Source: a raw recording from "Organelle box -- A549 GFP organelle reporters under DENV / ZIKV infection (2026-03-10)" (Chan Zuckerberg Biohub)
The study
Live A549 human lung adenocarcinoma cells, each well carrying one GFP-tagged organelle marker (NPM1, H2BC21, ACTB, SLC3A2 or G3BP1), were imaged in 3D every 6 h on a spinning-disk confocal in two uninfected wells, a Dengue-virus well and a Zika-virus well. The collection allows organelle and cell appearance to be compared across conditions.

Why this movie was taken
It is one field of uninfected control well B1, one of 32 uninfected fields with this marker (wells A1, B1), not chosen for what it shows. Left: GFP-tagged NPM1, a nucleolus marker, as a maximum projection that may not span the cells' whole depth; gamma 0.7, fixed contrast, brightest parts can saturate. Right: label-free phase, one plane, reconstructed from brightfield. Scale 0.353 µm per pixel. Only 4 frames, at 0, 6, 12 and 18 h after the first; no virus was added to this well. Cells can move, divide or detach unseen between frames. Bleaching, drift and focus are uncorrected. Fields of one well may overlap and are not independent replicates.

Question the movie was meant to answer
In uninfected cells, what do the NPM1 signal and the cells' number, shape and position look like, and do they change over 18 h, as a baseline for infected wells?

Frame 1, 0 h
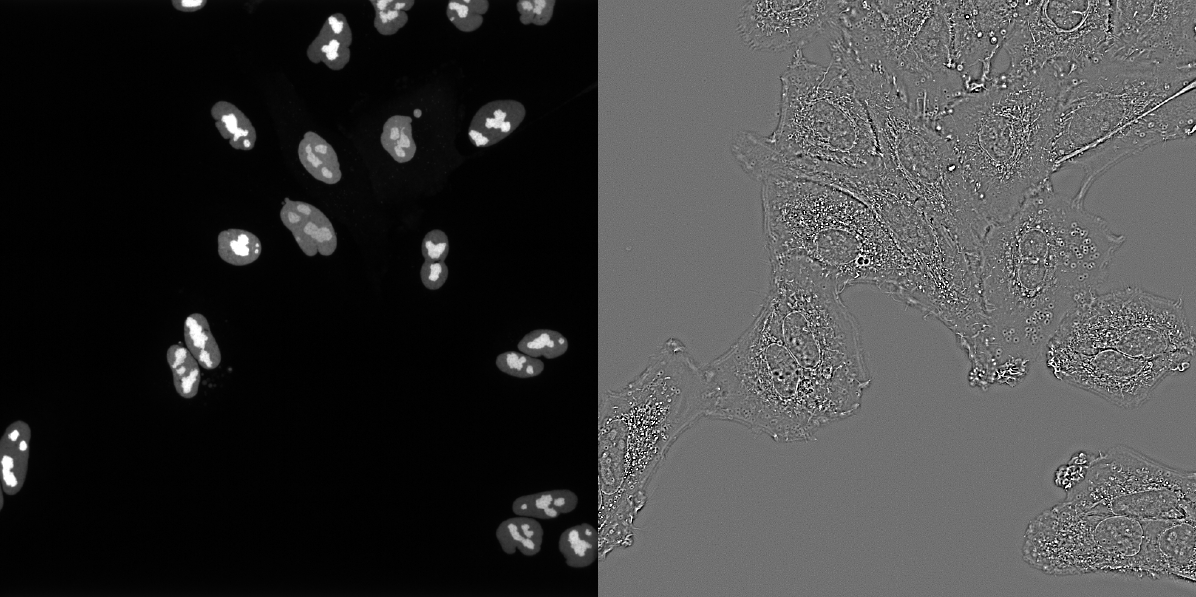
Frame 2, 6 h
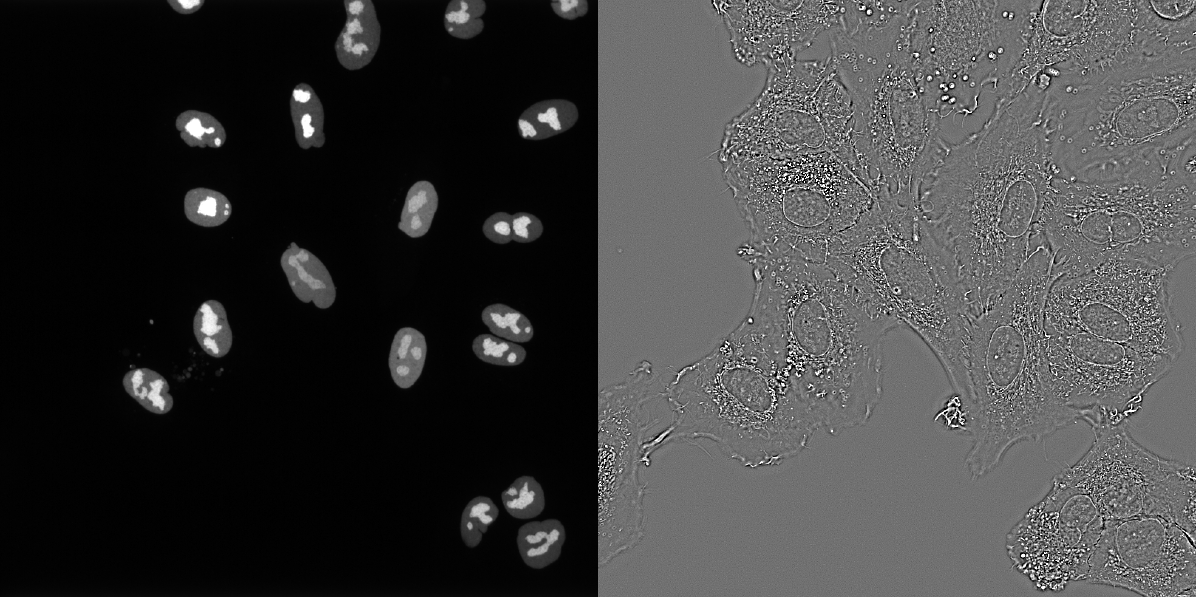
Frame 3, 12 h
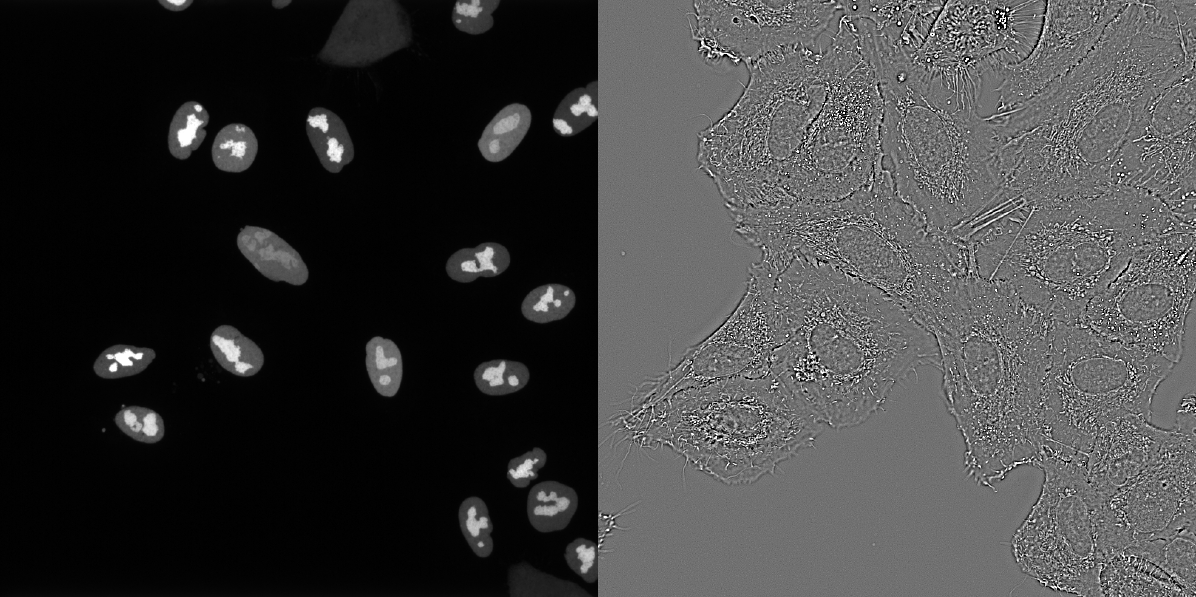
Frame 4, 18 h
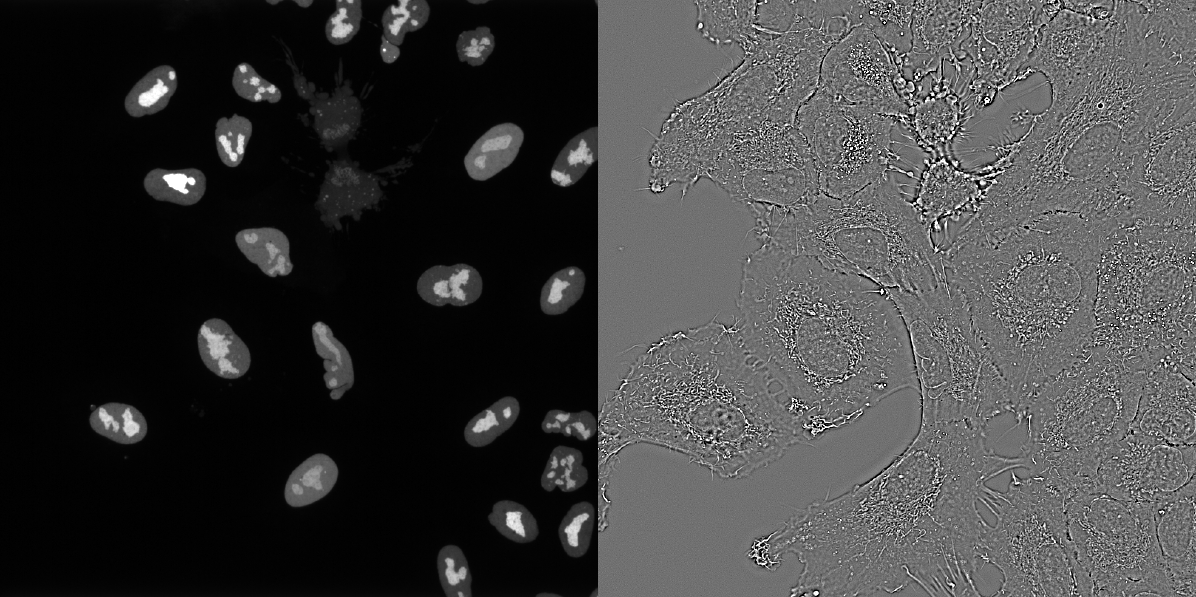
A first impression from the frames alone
A minority of interphase cells holds NPM1 at persistently low nucleolar partitioning, possibly as an inherited state. Frames: three adjacent nuclei have weak nucleoli over an unusually bright nucleoplasm at 0 h. Similar nuclei number three at 6 and 12 h and four at 18 h, while neighbours keep high contrast. The notes found ordinary summed signal, so altered partitioning is likelier than low expression. Established: NPM1 exchanges between nucleolus and nucleoplasm, and partitioning depends on rRNA supply and NPM1 binding or oligomerisation. Inference: adjacency at the start and two dim nuclei where one had been suggest a clonal state, such as low rRNA synthesis, a different tagged-to-untagged NPM1 ratio, altered phosphorylation or aneuploidy. It also means that low contrast alone would not identify infection.

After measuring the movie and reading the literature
Two classes of cell differ in nucleolar NPM1
In four uninfected fields of a lung cancer reporter line, 41 of 233 nucleus views hold tagged NPM1 only weakly in the nucleolus, and 7 of 7 pairs of presumed newborn sister cells matched in this trait, so the line probably contains two kinds of cell, although the cause is untested.

What cannot be settled here comes first. The record does not say how the reporter line was made; there is no sequencing, antibody stain, rRNA label, z-stack or continuous lineage. The cause of the difference is therefore untested.

NPM1 normally concentrates in the nucleolus and exchanges with the nucleoplasm (established). In this uninfected field most nuclei show roughly three- to sevenfold enrichment, but 3 of 15, 3 of 16, 3 of 17 and 4 of 18 show only about twofold at the four time points. Their nucleoplasm is brighter, their nucleoli dimmer, and their summed signal similar. The protein is differently distributed, as the first reader said. Focus, saturation, gamma and black point do not explain it; the maximum projection could bias the ratio and could not be checked, though it is unlikely to brighten one compartment and dim the other.

Low nuclei occur in all six movies opened. In the four uninfected ones, 41 of 233 nucleus views are low and only 4 intermediate. Views repeat cells.

Persistence is supported but short. Among strict 6 h links in uninfected fields, 9 are low-low, from 7 cells, and 3 switch directly between classes; two of the three are wrong matches by eye and one is a rounding edge nucleus. Two low cells stayed low for 12 h; none was strictly tracked for 18 h.

Newborn sisters can be recognised by NPM1 left in the cytoplasm. All 7 classed pairs matched, four low and three high (p=0.012; 0.048 after dropping the two weakest pairs). Nearby non-sister pairs containing a low nucleus were both low in only 6 of 24, against 4 of 4 for sisters. Against this, one high pair differed widely, a Dengue telophase pair would count as mixed and was left out, and sisters share cell-cycle timing. The adjacency at 0 h is partly explained by one such pair. Low mothers giving low daughters is suggested in one other field but not tracked.

My reading, with probability about 0.7, is two stable cell classes. A difference in the tagged gene or its allele ratio is the likeliest cause (about 0.5); an inherited nucleolar state or a shared cell-cycle state remains open. The nearest opened paper shows that NPM1 mutation and mutant to wild-type ratio alter localisation through mixed oligomers (PMC5383266); knock-in pools also carry imprecise alleles (PMC12075812). What is left as new is the two-peaked enrichment with matching sisters in this line, not found in the searches made. For this dataset, low NPM1 contrast in one cell is not evidence of infection. Cloning, sequencing the NPM1 locus and total-NPM1 staining would decide.

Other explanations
1. Inherited physiological state of NPM1 or the nucleolus (low rRNA synthesis, phosphorylation, aneuploidy) with the same tag genotype: about 0.2. For: sisters would also match. Against: sharp gap (4 of 233 intermediate), nucleolar area close to normal. Not excluded.
2. Cell-cycle stage or a state lasting hours that sisters share by synchrony: about 0.2. For: sisters are synchronous, so concordance alone cannot exclude it; nucleoli do soften before mitosis (B1_15, R 5.18 then 2.8, then bright); strict tracks of low cells are short. Against: low nuclei span 1048-2122 px (10th-90th percentile) like high ones; newborn pairs of both classes carry cytoplasmic haze; two low cells stay low through three frames.
3. Stress or dying cells: about 0.05 in uninfected fields. Against: in the crops viewed, low cells look spread and intact in phase. Probably adds low nuclei in virus fields.
4. Infection: excluded as general cause, since four of four uninfected fields contain the class.
5. Focus, saturation, bleaching, gamma or projection: about 0.03; all but projection checked.
6. Low expression: against, summed signal 446 vs 490.

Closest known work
Nearest opened: PMC5383266. Transfected eGFP-NPM1 wild type is nucleolar, C-terminal mutants are displaced, and localisation depends on the mutant to wild-type ratio through hetero-oligomers. Same: NPM1 genotype and dose set its distribution. Different: transient transfection, mainly cytoplasmic shift, no two-class reporter line. Left as new: a two-peaked nucleolar enrichment in this uninfected line, with matching sisters.
PMC5838202 (opened): HeLa NPM1 occurs in nucleoplasmic and nucleolar oligomer pools; bulk biochemistry, no single cells.
PMC12075812 (opened): knock-in populations carry perfect and imprecise alleles, a plausible source of subclones; not NPM1, and most positive cells localised as expected.
PMC7397901 (opened, keyword passages only): nucleolar proteome imaging; passages shown do not describe this split.
PMC4786410, PMC5827731, PMC5133708: abstracts only; NPM1 phase separation and stress-driven translocation, no stable classes.

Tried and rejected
Infection, focus, saturation, gamma, black point and low expression were tested and rejected as causes. A purely proximity-based explanation of sister likeness was tested against non-sister neighbours. Linking with a 60 px gate added wrong matches (0 h dim nucleus at 318,158 linked to a bright one), so 40 px is used. The six-movie link totals (102 high-high, 24 low-low, 2 low-to-high, 3 high-to-low) include virus fields and are not used as main evidence. Telophase and unpaired haloed cells were not classed. Frequencies were not compared between conditions. No literature search was left.

